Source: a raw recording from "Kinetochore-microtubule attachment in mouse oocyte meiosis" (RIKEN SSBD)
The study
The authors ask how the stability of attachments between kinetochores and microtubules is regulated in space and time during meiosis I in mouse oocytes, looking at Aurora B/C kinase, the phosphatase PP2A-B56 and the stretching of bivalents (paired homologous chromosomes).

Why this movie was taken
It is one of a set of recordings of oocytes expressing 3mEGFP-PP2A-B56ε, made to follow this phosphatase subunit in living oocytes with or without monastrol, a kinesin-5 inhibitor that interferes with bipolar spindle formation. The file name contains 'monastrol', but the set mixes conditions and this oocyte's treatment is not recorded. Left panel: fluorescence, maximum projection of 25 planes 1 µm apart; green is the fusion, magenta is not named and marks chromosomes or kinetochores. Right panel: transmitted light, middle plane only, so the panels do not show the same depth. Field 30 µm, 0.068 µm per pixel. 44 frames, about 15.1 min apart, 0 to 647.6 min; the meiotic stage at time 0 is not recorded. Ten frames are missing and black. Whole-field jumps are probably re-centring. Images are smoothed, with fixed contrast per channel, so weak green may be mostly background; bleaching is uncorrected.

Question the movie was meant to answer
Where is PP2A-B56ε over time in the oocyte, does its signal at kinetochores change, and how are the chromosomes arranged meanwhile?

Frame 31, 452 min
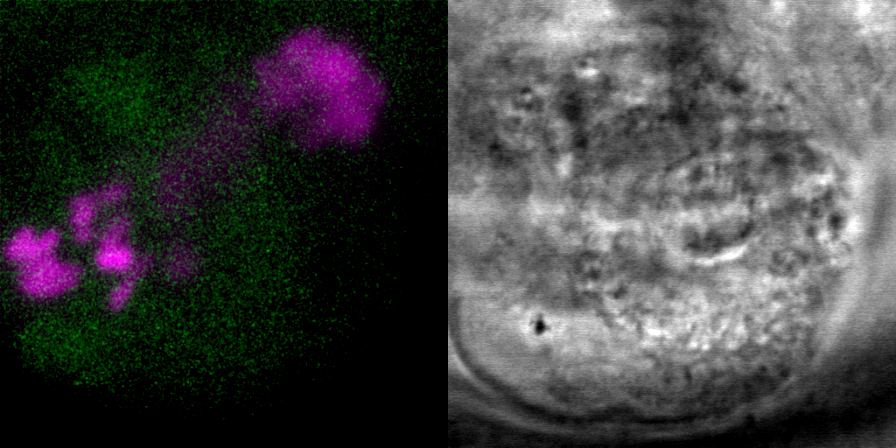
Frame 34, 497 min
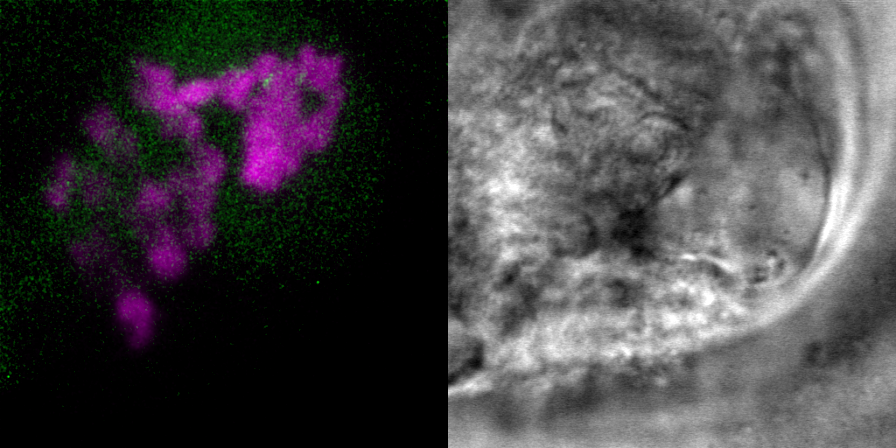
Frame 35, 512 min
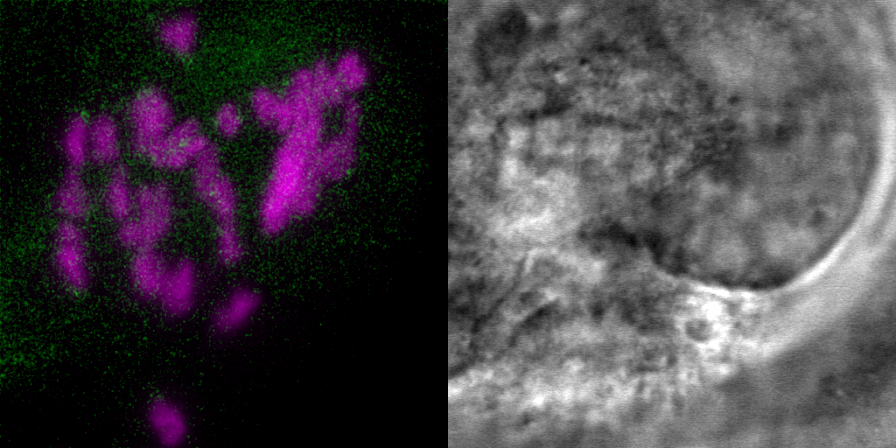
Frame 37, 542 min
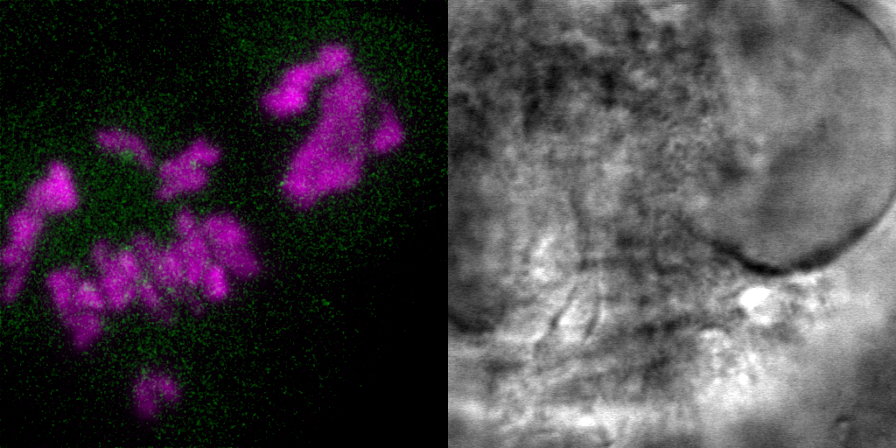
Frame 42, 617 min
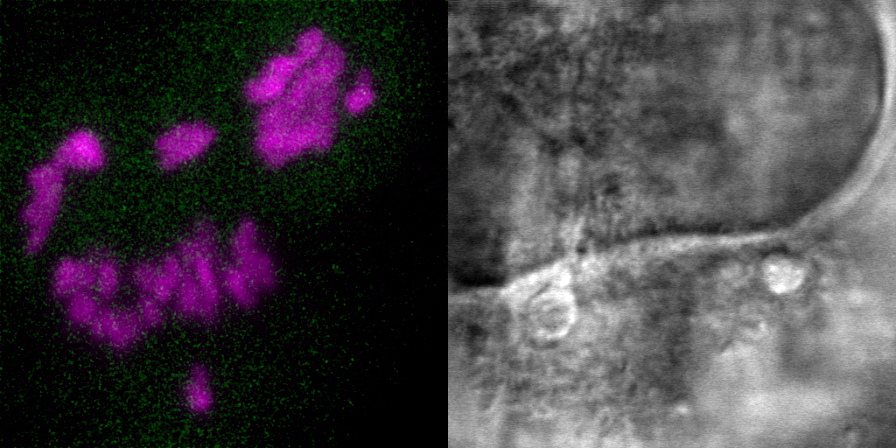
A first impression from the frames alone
Chromosomes near the oocyte's set end up on the polar-body side, possibly through repartitioning after anaphase I. Frames: at 512-542 min many loose chromosomes lie between and beside the two groups. At 557 min (notes) the chain and compact body share a fusion-containing lobe with the band. By 602-617 min they lie on the dense set's side of a transmitted-light boundary, and they stay there at 648 min. The chain, single body and dense set keep fixed spacing while the band rearranges and moves. Known: anaphase I normally settles which homologue goes to which cell. Inference: if the boundary formed or moved late, chromosomes could be lost from the oocyte or moved into the polar body after anaphase, a route to aneuploidy separate from misattachment. Alternatively they always belonged to a loosely dispersed polar-body set. Similar total areas on the two sides at 648 min favour that, but cannot exclude an error in one or two chromosomes.

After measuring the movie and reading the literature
Chromosomes stranded beside a late-appearing meiotic cell boundary
In one mouse oocyte with a disordered first meiotic division, a few chromosomes stayed between the two main groups and ended on the presumed polar-body side of a boundary first seen about an hour later; whether they changed sides cannot be decided from this recording.

The decisive tests could not be made. No membrane marker, z-stack or uninterrupted track exists, and no chromosome was followed from one set to the other. Of four movies, two never divide, and one of the two dividing oocytes shows the arrangement.

In a normal first meiotic division homologue sets separate and a furrow promptly pinches off a small polar body. Here, at 497-527 min, many loose chromosomes lie between a dense set and the future oocyte set. By 542 min most gather into a band resembling a metaphase II plate, but a chain and a compact body do not. At 648 min they lie on the dense set's side of a visible boundary, the band on the other. From 557 min they move roughly rigidly with the dense set, with 15% shrinkage, while the band's distance from them doubles. So the reader's observation stands.

Late closure is less secure. By eye a furrow tip enters at 512-557 min and a continuous line is first seen at 602 min, after two missing frames. My edge test did not confirm it: it exceeded chance at only 3 of 10 points at 557 min and 4 of 10 at 602 min, and missed most of the line plainly visible later, so it is uninformative. The green lobes seem to show the stragglers passing from the band's compartment to the dense set's, but green already gathers around chromosomes before division, in this oocyte and in L8. Lobes are not cells.

The DNA budget also weakens. Uncorrected, stragglers plus dense set against band gives about 22:18. But when L8's chromosomes bunch together, the same DNA reads about 25% lower. Corrected for that, the split is about 24:16, or 17:23 if the stragglers are counted with the band. Neither grouping is excluded, and several dyads could be misplaced.

I still favour a scattered polar-body set enclosed by slow cytokinesis, at about 50%, because the stragglers travel with the dense set. That shows only that they were off the MII spindle. Repartition stands at about 25%; a depth artefact of the single transmitted plane about 15%. The cause is untested; long imaging, fusion overexpression or drug could contribute (inference).

The dataset abstract does not mention this; the paper could not be opened. Lagging chromosomes with altered or regressing furrows in live mouse oocytes are known (PMC3256179). What is left as new is one oocyte's stragglers beside a boundary seen late.

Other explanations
(a) Repartition: one or more dyads of the oocyte's anaphase set were cut off by the late boundary, about 25%. For: open-looking furrow by eye at 542-557 min, intermixed sets at 497-527 min, and an overlap-corrected budget of about 24:16. Against: nothing decisive; no chromosome is seen to change anaphase set or cell, and frames 32-33 are missing.
(b) Boundary already complete at another depth, appearing late because one transmitted plane was rotated or refocused, about 15%. For: single plane, fitted rotation of 3-6 degrees, re-centring jumps. Against: the line progresses in order by eye.
(c) Ordinary missegregation at anaphase I (unequal sets from the start), stragglers correctly in the polar body, about 5%: same corrected budget, no test.
(d) C and S in a separate fragment, about 5%: frame 44 green near S is lower (about 7-26) than at D (about 26-33), and the two regions differ in texture; no second boundary seen.
Could the display produce it? Yes in part: a 25 µm maximum projection can put objects at different depths side by side and undercounts compact chromosomes by about 25%; green lobes follow chromosomes. It cannot easily produce the clear frame 44 separation.

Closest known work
PMC3256179 (opened, passages), Chen 2012, is nearest. Same: live mouse meiosis I with anaphase/telophase lagging chromosomes, misplaced furrows and furrow regression (7.5% of controls); most control oocytes with laggards completed cytokinesis. Differs: the passages read do not follow which cell stragglers enter. Left as new: one oocyte where stragglers lie beside a boundary seen late, without proof of transfer.
PMC4319955 (opened, passages), PLK1 inhibition: same, lagging chromosomes; differs, none of the inhibited oocytes extruded a polar body.
PMC4074394 (opened, passages), DMSO: same, large polar bodies and disturbed cytokinesis; differs, no chromosome tracking.
PMC3878103 (opened, passages), MKlp2 inhibition: same, incomplete cytokinesis; differs, telophase I block.
PMC7072534 (opened, passages): review describing the source result, no partition.
PMC4412107 (not opened), C. elegans: abstract reports lagging univalents and preferential loss of an extra X at anaphase I.

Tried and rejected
DNA budget as proof of a 20:20 split: used in my first draft, withdrawn after the L8 compaction control showed about 25% undercount. Green lobes as a cell map: rejected by the pre-division control; monopolar L15 lacks the gradient (13.1 against 15.4 at frame 28) and L14 is mixed (15.7 against 12.8; 7.3 against 8.1). Automated edge test of closure: failed its positive control. Connected-component areas: chain and band merge at frame 38. Single-body size as a one-dyad ruler: 2.95-6.69 µm², too variable. Centromere counts: not attempted, puncta too faint. Tracing from anaphase: black frames 29, 32, 33 and re-centring. Literature on post-anaphase repartition: none found.

